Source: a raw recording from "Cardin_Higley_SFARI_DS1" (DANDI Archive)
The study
MeCP2 regulates gene expression; its loss causes Rett syndrome and its excess causes MECP2 duplication syndrome. The authors used widefield calcium imaging of the neocortex in awake, head-fixed mice to compare large-scale activity in control, MeCP2 knock-down and MeCP2 overexpression animals.

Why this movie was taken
It is one excerpt from that collection, not chosen for its content, and may be uneventful. Female mouse 20030, CRISPR MeCP2 knock-down, Day 2 Session 1, spontaneous activity with air puffs; puff times are not given, and no running or face-movement trace is listed. Dorsal neocortex, both hemispheres from above. Left: GCaMP fluorescence (470 nm excitation), brighter with pooled neural activity, blood-flow corrected by the authors. Right: dF/F against each pixel's mean in this clip, black -2.2% to white +3.6%, so grey levels are relative to the clip, not to a rest period. Each pixel pools many cells. 200 frames, 0 to 59.7 s, about 0.3 s apart, each averaging 3 raw frames; every 4th image line used, enlarged and smoothed. Midline and rear-vein changes are likely residual blood signal; mottling is noise. No motion or bleaching correction was added. Scale not recorded; the view may be rotated or mirrored.

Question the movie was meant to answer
How does cortical calcium signal vary over space and time in this awake knock-down mouse, and how alike are the two hemispheres?

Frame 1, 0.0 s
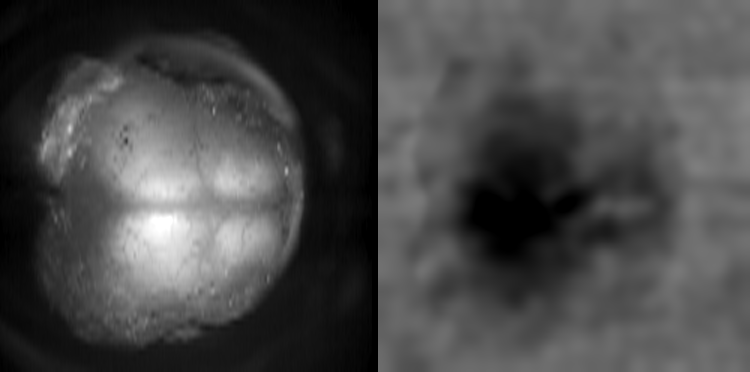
The mouse's dorsal neocortex is a sheet of interconnected areas, mirrored across the midline, where excitatory neurons and local inhibitory cells exchange signals with the thalamus and, through the corpus callosum, with the opposite hemisphere. When neurons fire, calcium enters through voltage-gated channels and GCaMP brightens; each pixel pools many cell bodies and processes, so it reports population activity, slowed by the indicator, rather than single spikes. In awake mice, arousal and movement, through cholinergic and noradrenergic input, are known to shift this activity over seconds, and an air puff can add a sensory and arousal response. MeCP2 knock-down could alter gene expression that tunes synapses and excitability; the clip probes the resulting large-scale dynamics, but one animal without a control cannot show the effect of knock-down.

The cortex begins in a low state: medial cortex on both sides of the midline sits well below its own clip average, at the bottom of the scale, while lateral territory and the smaller pair of medial fields lie nearer their mean. The dip is broadly bilateral but uneven, spreading further laterally in one hemisphere. This probably reflects reduced pooled firing, perhaps in a quieter moment, although residual blood signal may deepen it at the midline. The patchy raw brightness mainly reflects indicator expression and optical access, not activity.

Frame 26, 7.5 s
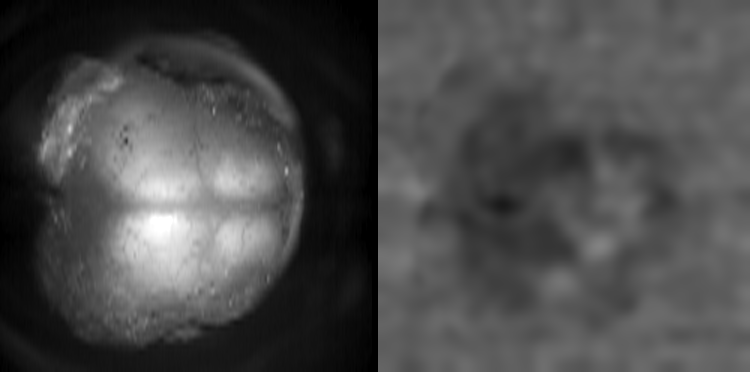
The medial cortex swings between low and near- or above-average states, so the opening dip now looks like one trough in a recurring fluctuation rather than a settled quiet state. The dip first deepens at 0.3 s; the large fields of both hemispheres then recover to average by 1.2 s, fall again by 1.8 s and rise above average around the midline at 3.6 s. They drop sharply to another trough at 4.2 s, flash briefly above average at 5.4 s, and sink once more, lowest at 7.2 s, before partly recovering now. That both hemispheres rise and fall together fits shared thalamic or neuromodulatory drive plus callosal coupling, which can synchronise pooled firing, though this signal cannot separate these inputs.

The smaller pair of fields does not simply follow: at times it stays near average while the larger fields are low, as now, with small parts above it, suggesting regional differences. Fine left-right matching is looser, with the strongest patch now in one hemisphere. Small spots along the midline may be residual blood signal. Without puff or movement times, a trigger cannot be assigned.

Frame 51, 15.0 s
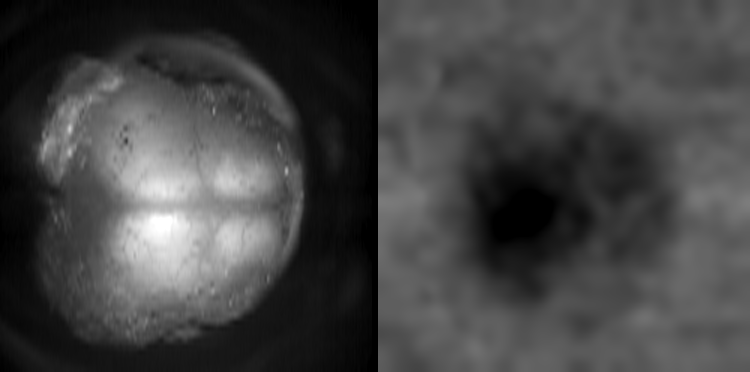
The cortex spends this interval below its clip average, in repeated dips that are interrupted by short rebounds. Both hemispheres are near average at 8.7 s, fall together by 9.9 s and reach the deepest point at 10.5 s, when the medial large fields lie about 2% below their mean. They rebound by 11.1 s, first along the midline while their flanks stay low, but drop again by 11.7 s and only partly recover by 12.6 s. At 13.8 s the large fields are low on both sides while part of one smaller field stays near or above average. By 15.0 s the medial large fields are again close to the bottom of the scale, and both smaller fields are now low too.

A fall within about a second that spans the hemispheres probably reflects a shared loss of excitatory or neuromodulatory drive: fewer neurons fire, and calcium is pumped out faster than it enters. The shape differs each time, with the midline relatively spared at 11.1 and 13.8 s but at the core now, so areas seem to join in varying combinations. The present core straddles the midline and reaches further into one hemisphere; residual blood signal may deepen it there. No trigger can be assigned.

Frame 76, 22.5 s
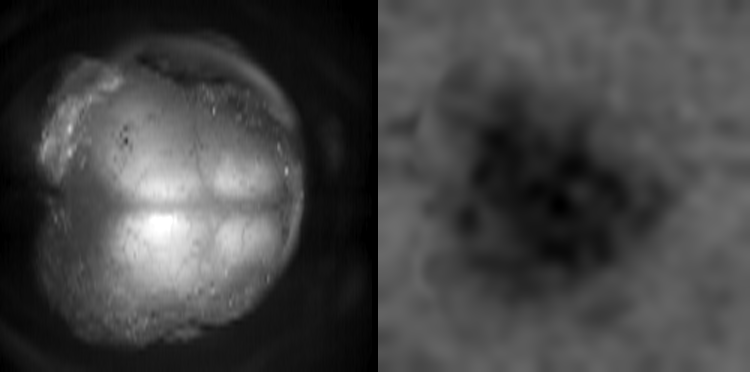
The cortex now holds a sustained low state instead of rebounding as it did earlier: every sampled moment across these 7.5 s leaves the medial fields of both hemispheres below their clip average. This probably reflects weaker shared excitatory or arousal-related drive; in other awake mice, quiet stretches carry less pooled activity than movement, but behaviour is unknown here and slow residual blood signal could contribute.

Areas still vary within this state. The low spreads through both pairs of fields by 16.2 s, then the smaller pair recovers to near average by 18.6 s while the large fields stay down, and dips again by 20.1 s, so regional circuits add their own fluctuations to the common drive. Left-right matching is good in broad outline but loose in detail: at 21.3 s the deepest core sits mainly in one large field, and by 22.5 s the low is again broad and patchy. Because the baseline is the clip mean, activity must be higher elsewhere in the clip.

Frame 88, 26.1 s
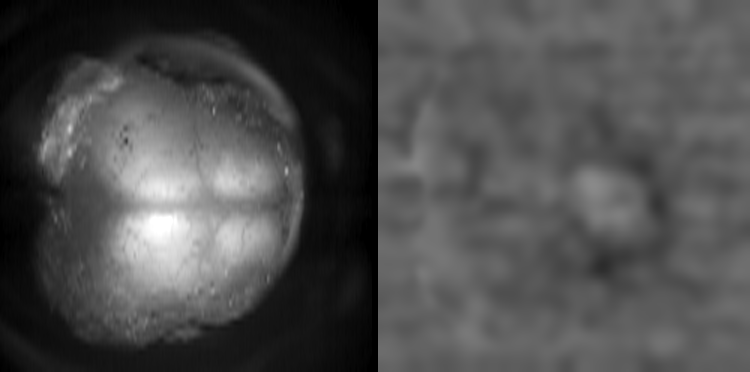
The cortex breaks out of its sustained low state, and its two pairs of fields take clearly different courses. The medial low lifts on both sides by 23.7 s and returns moderately at 24.3 s. The large fields then sink together to the bottom of the scale at 25.5 s, while the smaller pair's medial parts climb toward average. By 26.1 s the large fields are back near average, and those medial parts rise above it in both hemispheres, with lower patches at their outer edges.

A rebound within about 0.6 s probably reflects renewed synchronous excitation, with calcium influx again outpacing clearance. The smaller pair's earlier rise suggests its own thalamic or local input on top of the shared drive; a spreading wave is possible, but the sampling does not establish one. Callosal coupling or common input could keep the two sides together. Residual blood signal may contribute at the midline, though the rise extends into cortex on either side. An unseen puff or movement remains possible.

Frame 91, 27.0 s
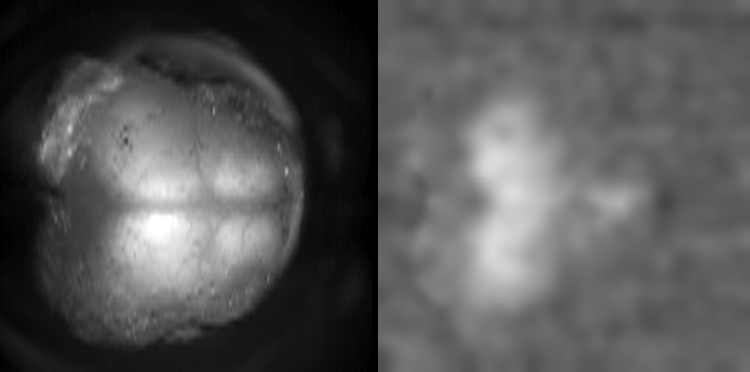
The large fields of both hemispheres now become active together, in the strongest rise seen so far. Medial parts of the smaller pair stay slightly above average from 26.1 s onward, but they are soon overtaken: the large fields brighten diffusely at 26.4 and 26.7 s, and by 27.0 s a band reaching from the midline well into both hemispheres stands nearly 2% above its mean. Far lateral cortex stays near average.

The climb is a ramp rather than a single jump: the medial large fields gain ground in each 0.3 s step from well below average at 25.8 s. This probably reflects neurons being recruited progressively, driving calcium in faster than it is cleared, though accumulation and indicator lag could smooth a sharper onset. Shared thalamic or arousal-related input, reinforced by callosal connections, could explain the close left-right match; the order of areas within the band is unresolved. Blood signal usually changes more slowly, so it is a less likely main cause, though it may contribute at the midline. A puff or movement could have triggered this, but spontaneous activity remains possible.

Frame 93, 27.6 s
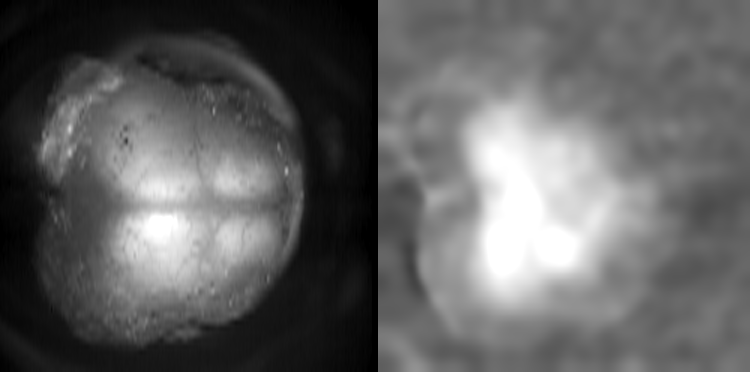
The cortical burst keeps growing and recruits neighbouring areas instead of ending as a brief pulse. The band in the large fields intensifies by 27.3 s, reaching the top of the scale around the midline, while territory toward the smaller pair rises weakly. By 27.6 s that territory is strongly active in both hemispheres, including the near parts of the smaller fields, but far lateral cortex changes much less.

This order probably reflects excitation relayed through cortico-cortical connections, or areas receiving shared input at different delays; 0.3 s sampling cannot separate these. Indicator lag and calcium accumulating during continued firing could add to the climb. Both hemispheres join, but one grows an intense patch beside its smaller field that its partner matches only weakly, so common drive is shaped by local circuits.

Thin bright-dark outlines now appear along the tissue edge, suggesting slight movement. That makes a body movement or puff response more plausible. The brain image as a whole shifts too little to produce changes of this size inside the cortex, so the broad rise is not a motion effect.

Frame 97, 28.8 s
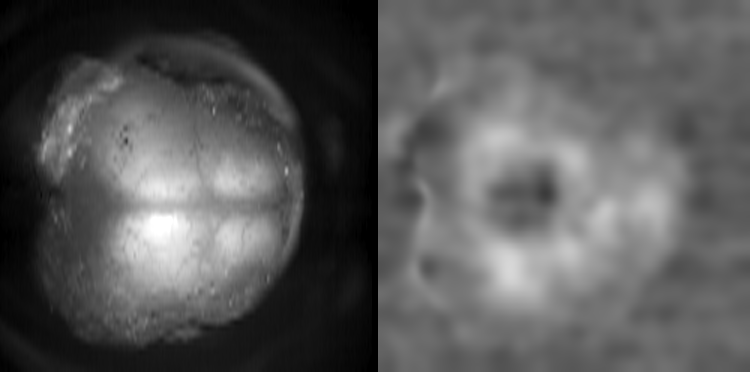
The burst is now ending from its centre outward, leaving a ring of active cortex around a medial core that has gone below its clip average. The core, which straddles the midline, weakens by 28.2 s, hollows out by 28.5 s and is low by 28.8 s, while more lateral parts of both large fields stay above average. One large field holds an intense patch through 28.5 s; its partner's is weaker, and both then fade. Meanwhile the far parts of the smaller pair become moderately active, so areas leave and join the event at different times.

Recruited inhibition and spike-frequency adaptation probably cut firing first where it was strongest, letting calcium clearance win; lingering input may sustain the rim. However, blood volume rises about a second after activity in other mouse studies, so imperfect correction could deepen the midline core. Continued shifts at the tissue edge keep a movement or puff response plausible.

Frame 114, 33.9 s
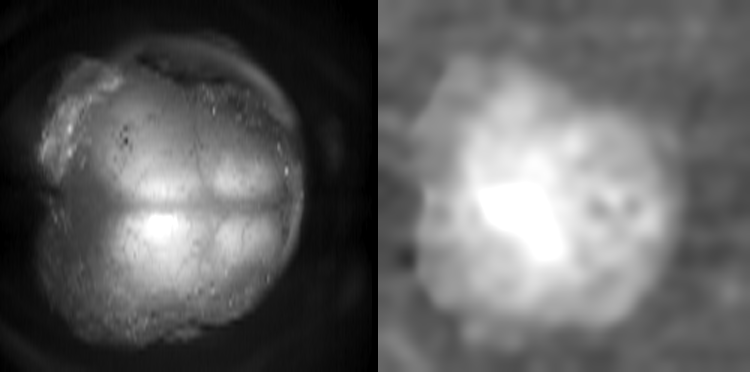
The cortex has entered a prolonged high-activity state made of repeated surges, so the previous note's "ending" was only a lull. The hollow core deepens until 29.4 s while the smaller pair and the surrounding rim stay active, then refills quickly, and by 30.6 s both pairs of fields are active, strongest at the end of the large fields farthest from the smaller pair. Activity stays broad at 31.2 s and is intense there again at 32.1 s. By 33.0 s most cortex is only near or modestly above average and the midline core is low again, but by 33.9 s a still broader surge reaches lateral cortex in both hemispheres.

Sustained arousal-related drive probably keeps networks excitable, while adaptation and inhibition periodically cut firing. The core's return to low in the same place fits that, or residual blood signal. Blood signal is also a concern at the midline end of the large fields, probably the rear, where large veins meet. Both hemispheres join each surge, but at 33.9 s the peak straddles the midline and extends mainly into one. Tissue-edge shifts persist throughout and suggest continued movement, which could accompany arousal.

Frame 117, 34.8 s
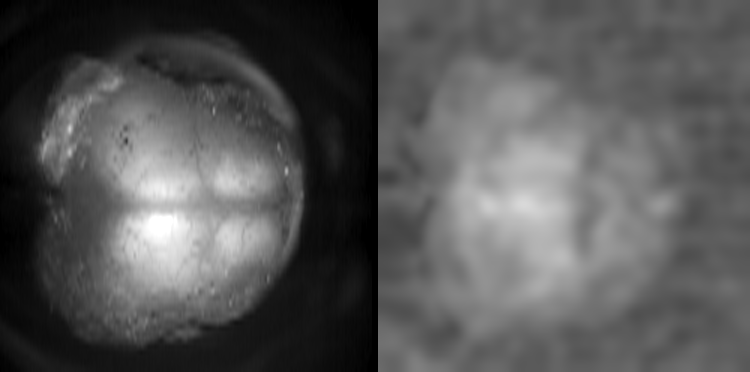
The surge peaks and then collapses almost as fast as it built. By 34.2 s the large fields of both hemispheres are at the top of the scale and closely matched, so the one-sided lean at 33.9 s was an early stage; the smaller pair and lateral cortex join more weakly. Activity shrinks to a core across the midline by 34.5 s, and by 34.8 s most cortex is only modestly above its clip average, weakest along the border between the two pairs.

Such a quick, bilateral fall probably reflects firing stopping nearly together as shared drive drops or inhibition takes over, letting calcium clear. The core here is the last to fade, whereas at 28.5 s it faded first, so central adaptation does not end every surge. Shifting outlines at the tissue edge, strong at 34.2 and 34.5 s, are gone by 34.8 s: movement probably accompanied the surge and paused as it ended, though displacement of the brain is far too small to account for the signal. The weaker border follows visible vessels and could be residual blood signal.

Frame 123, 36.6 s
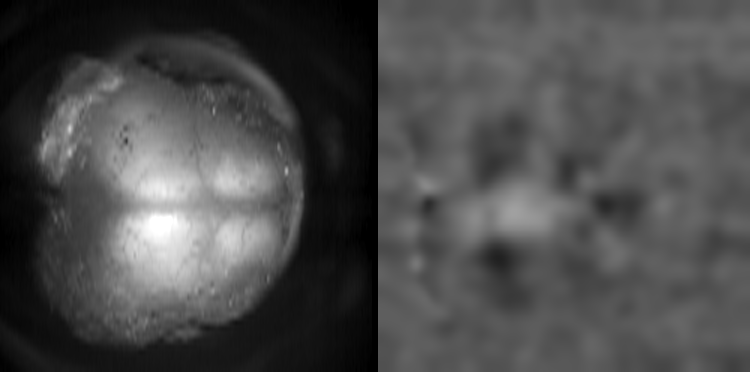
The global surge is over, and the cortex changes from widespread activation to a focal pattern: medial cortex along the midline is active while flanking cortex in both large fields falls below its clip average. Most cortex is near average by 35.1 s. A compact midline focus then strengthens at the end of the large fields farthest from the smaller pair at 35.4 and 35.7 s, broadens and shifts toward the smaller pair by 36.3 s, and weakens by 36.6 s as the paired flanking lows deepen.

The flanks probably combine post-surge adaptation with inhibition, while medial areas keep their own input. Their close mirror match fits shared drive or callosal coupling. The shift could be activity passing between neighbouring areas, but residual blood signal in midline vessels is a serious alternative. A faint ring around the smaller pair at 35.7 s soon breaks up. Tissue-edge outlines return at 35.4 s, so movement probably had not stopped at 34.8 s.

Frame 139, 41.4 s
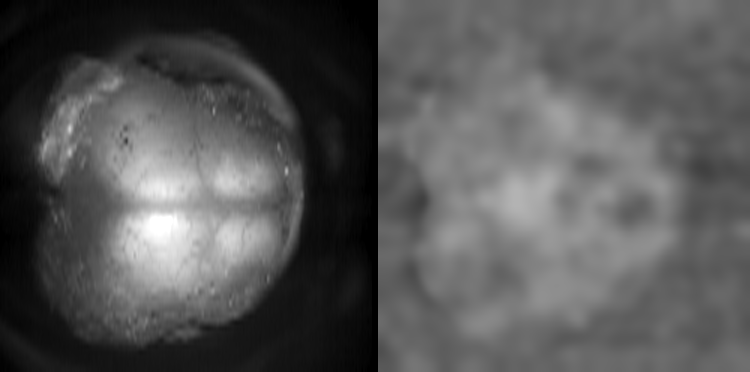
The cortex drops out of its high-activity state into a shared trough, then reactivates broadly. By 37.5 s both pairs of fields are well below their clip average, so the flanking lows at 36.6 s look like the leading part of a general fall rather than lasting suppression around a midline focus. The large fields return near average by 38.1 s, dip again by 39.0 s, and hover below average with smaller swings until 40.8 s; by 41.4 s both hemispheres are moderately active out to lateral cortex, strongest near the midline of the large fields.

The generally shallower dips probably reflect adaptation and inhibition wearing off, until renewed shared drive recruits the network within about 0.6 s. This rise is broader but weaker than the surge at 34.2 s, and its bilateral reach fits common input or callosal coupling. A spot at the midline between the smaller fields stays low from 38.1 s and only reaches average as the surrounding cortex brightens, so it is probably residual venous blood signal. The tissue edge is mostly quiet through the trough. It shifts at 39.6 to 39.9 s with only a partial, brief recovery, and again at 41.1 s just before the broad rise, so movement may go with activation but does not guarantee it.

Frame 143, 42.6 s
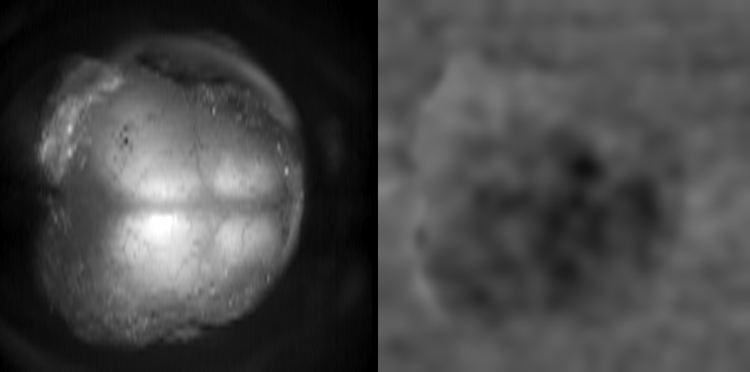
The broad reactivation collapses within about a second, and both hemispheres return to a shared trough. Areas leave in sequence: the smaller pair falls toward average by 41.7 s while the large fields stay active, and the large fields follow by 42.0 s. A low then forms along the border between the two pairs and at the midline, deepening by 42.3 s, before both pairs drop together by 42.6 s. Cortex at one large field's outer edge stays near or slightly above average.

Adaptation and inhibition probably ended firing area by area, then a loss of shared drive let calcium clear across the network. The early border low might mark the trough's starting point, but it lies near visible vessels and joins the midline spot that was already low, so residual blood signal may shape it. The later bilateral fall is too broad and abrupt for that alone. The deepest spot is one-sided, so local left-right matching remains loose. Shifts at the tissue edge subside to quiet levels by 42.3 to 42.6 s, so movement probably eased as activity fell.

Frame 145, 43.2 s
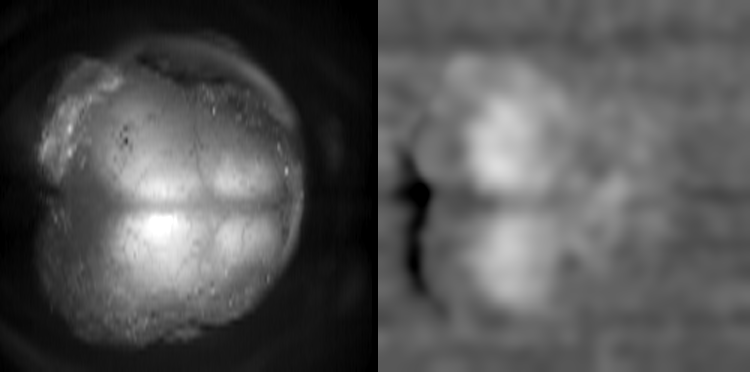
The cortex rebounds from the shared trough within 0.6 s, but activation is now concentrated in a mirrored pair of patches, one in each large field, rather than across the whole network. One hemisphere leads: by 42.9 s its large field, whose outer edge had stayed near average, rises slightly while the partner remains low. By 43.2 s both patches are strongly active and closely matched, though the leading side is stronger and extends further laterally. The smaller pair only returns to near or slightly above average.

Shared thalamic or arousal-related input probably reaches matching areas, with local excitability giving one side a head start; callosal relay from the leading side is also possible, but 0.3 s sampling cannot separate them. The midline stays much weaker than either patch, so midline blood signal does not explain this event. A strong dark strip along the tissue edge indicates abrupt movement, which fits a body movement or puff response. The strip is confined to the edge and the brain image itself barely shifts, so displacement does not create the paired patches.

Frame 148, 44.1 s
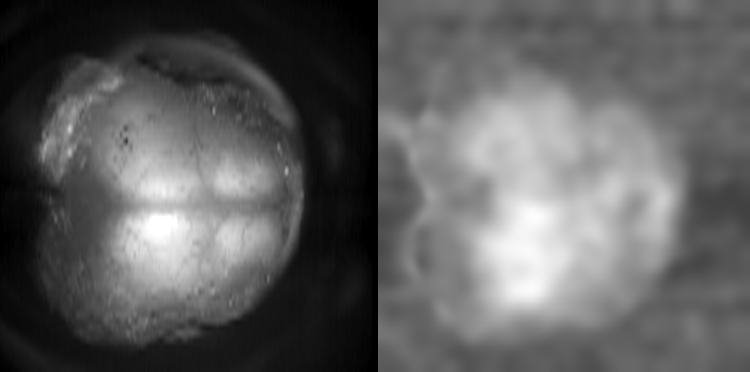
The paired activation grows from two patches into a network-wide surge, and the hemisphere that led at 43.2 s is overtaken by its partner. Both large fields stay active at 43.5 s, when the partner's patch is already slightly stronger and the smaller pair begins to rise near the midline. By 43.8 s activity joins across the border and midline. By 44.1 s the partner's medial field averages about 3% above its mean, reaching the top of the scale in places; the former leader is still climbing but only at about 2%, with a more diffuse patch.

Recurrent excitation and cortico-cortical relay probably recruit the smaller pair after the large fields, though delayed common input could do the same. Local differences in recruitment or inhibition may make the partner climb faster, so an early lead does not predict the stronger peak. The abrupt edge shift has largely gone by 43.5 s yet the cortical rise continues, so that shift alone cannot explain it. The smaller pair's bright outer rim is less certain, because it lies near the tissue edge, probably the front, and midline vessels.

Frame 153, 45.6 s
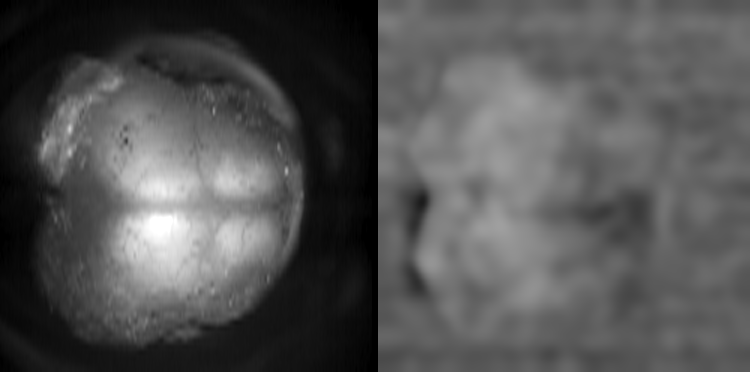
The surge peaks, contracts onto medial cortex and then dies away across both hemispheres. At 44.4 s the former leader's large field is still brightening and joins its partner more evenly, and the two nearly match by 44.7 s. By then the strongest activity has drawn into a core near the midline of the large fields, with the partner's field still trailing laterally. The core fades by 45.0 s and loses its distinct peak by 45.3 s. Now the large fields are only slightly above average, while the smaller pair is near or below it.

Lateral populations probably adapt or are inhibited first, while medial cortex keeps recurrent or shared input a little longer, as at 34.5 s; calcium clearance then outpaces influx everywhere. The narrow low along the midline between the smaller fields appears about a second after the peak and follows the vessels, so it is probably delayed residual blood signal rather than neuronal silence. Tissue-edge shifts continue, so movement probably accompanied the surge, but it outlasts the peak and does not track the cortical fall.

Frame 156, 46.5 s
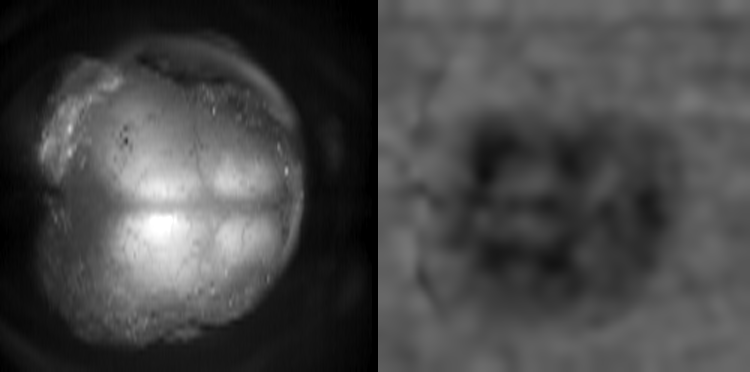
The cortex falls from the fading surge into another shared trough, with the steepest drop in the last 0.3 s. One large field keeps a lateral active patch at 45.9 s while its partner is only slightly above its clip average and the smaller pair is already near or below it. By 46.2 s that patch has nearly faded and small lows form toward the border between the pairs on both sides. By 46.5 s both pairs are low, deepest in mirrored flanks of the large fields, while strips of medial cortex on either side of the midline are relatively spared.

Withdrawal of shared excitation, with lingering adaptation and inhibition, probably silences both hemispheres nearly together. The flanking lows recall 36.6 s, so medial cortex may again keep its own input, this time without rising above average. The thin low along the midline, and some of the depth about two seconds after the surge peak, could be residual blood signal, but so abrupt and broad a fall is hard to explain by blood alone.

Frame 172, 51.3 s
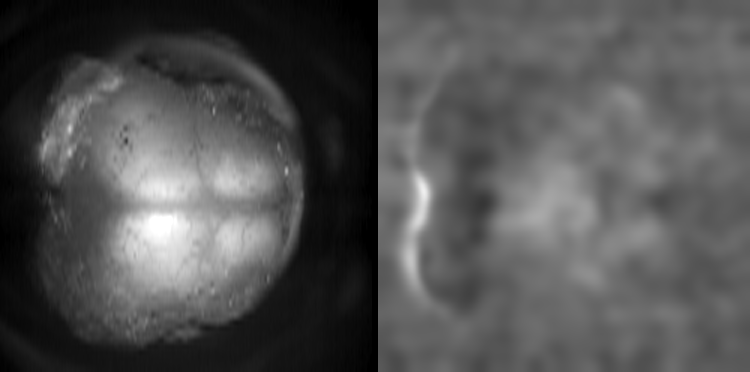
The trough deepens to one of the lowest, broadest states in the clip, then the cortex climbs out over about three seconds and becomes moderately active again. By 48.0 s both pairs of fields are far below average in both hemispheres, with the medial large fields near the bottom of the scale, so the medial sparing at 46.5 s was only a stage of the fall. The smaller pair recovers first, starting as a patch in each field by 48.9 s and nearing average by 49.2 s while the large fields stay low. The large fields return much of the way at 50.4 s, slip back at 50.7 s, and by 51.3 s medial cortex across the midline, toward the smaller pair, is above average.

Adaptation and inhibition after repeated surges probably suppressed firing, with recurrent excitation returning as they wore off; the smaller pair's earlier recovery again suggests its own input. The slower time course leaves more room for residual blood signal, especially in the low line between the smaller fields. The tissue edge is quiet during the trough, which fits a still mouse. A strong edge shift at 51.3 s then indicates movement, perhaps with arousal, and makes the low margin beside it uncertain.

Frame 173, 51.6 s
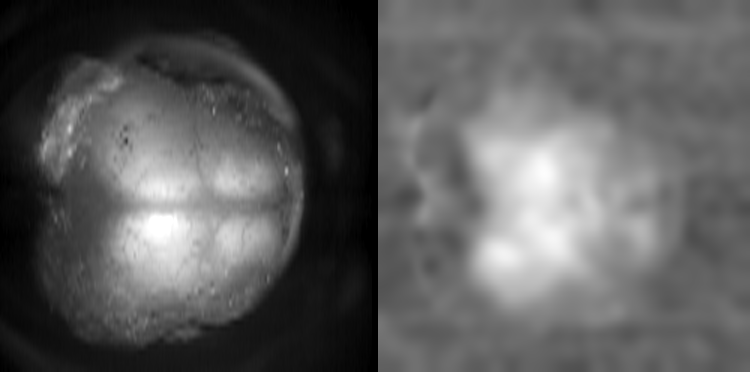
Both hemispheres ignite together, as the modest medial reactivation at 51.3 s becomes a strong surge within 0.3 s. Both large fields rise from near average to close to the top of the scale, well out from the midline. The smaller pair joins more weakly, and far lateral cortex changes little. Such a jump probably reflects many neurons driven to fire nearly together by shared thalamic or arousal-related input, amplified by recurrent and callosal excitation in networks recovered from the trough.

The hemispheres match in timing and extent but not in detail: one large field peaks in a single medial patch, the other in two, one further lateral, so local circuits probably shape the common drive. The strong edge shift of 51.3 s has largely gone while cortex brightens, so displacement alone cannot explain the rise. As at 43.2 s, abrupt movement accompanies the onset of a surge, which fits a movement-related or puff response, though its cause remains unknown.

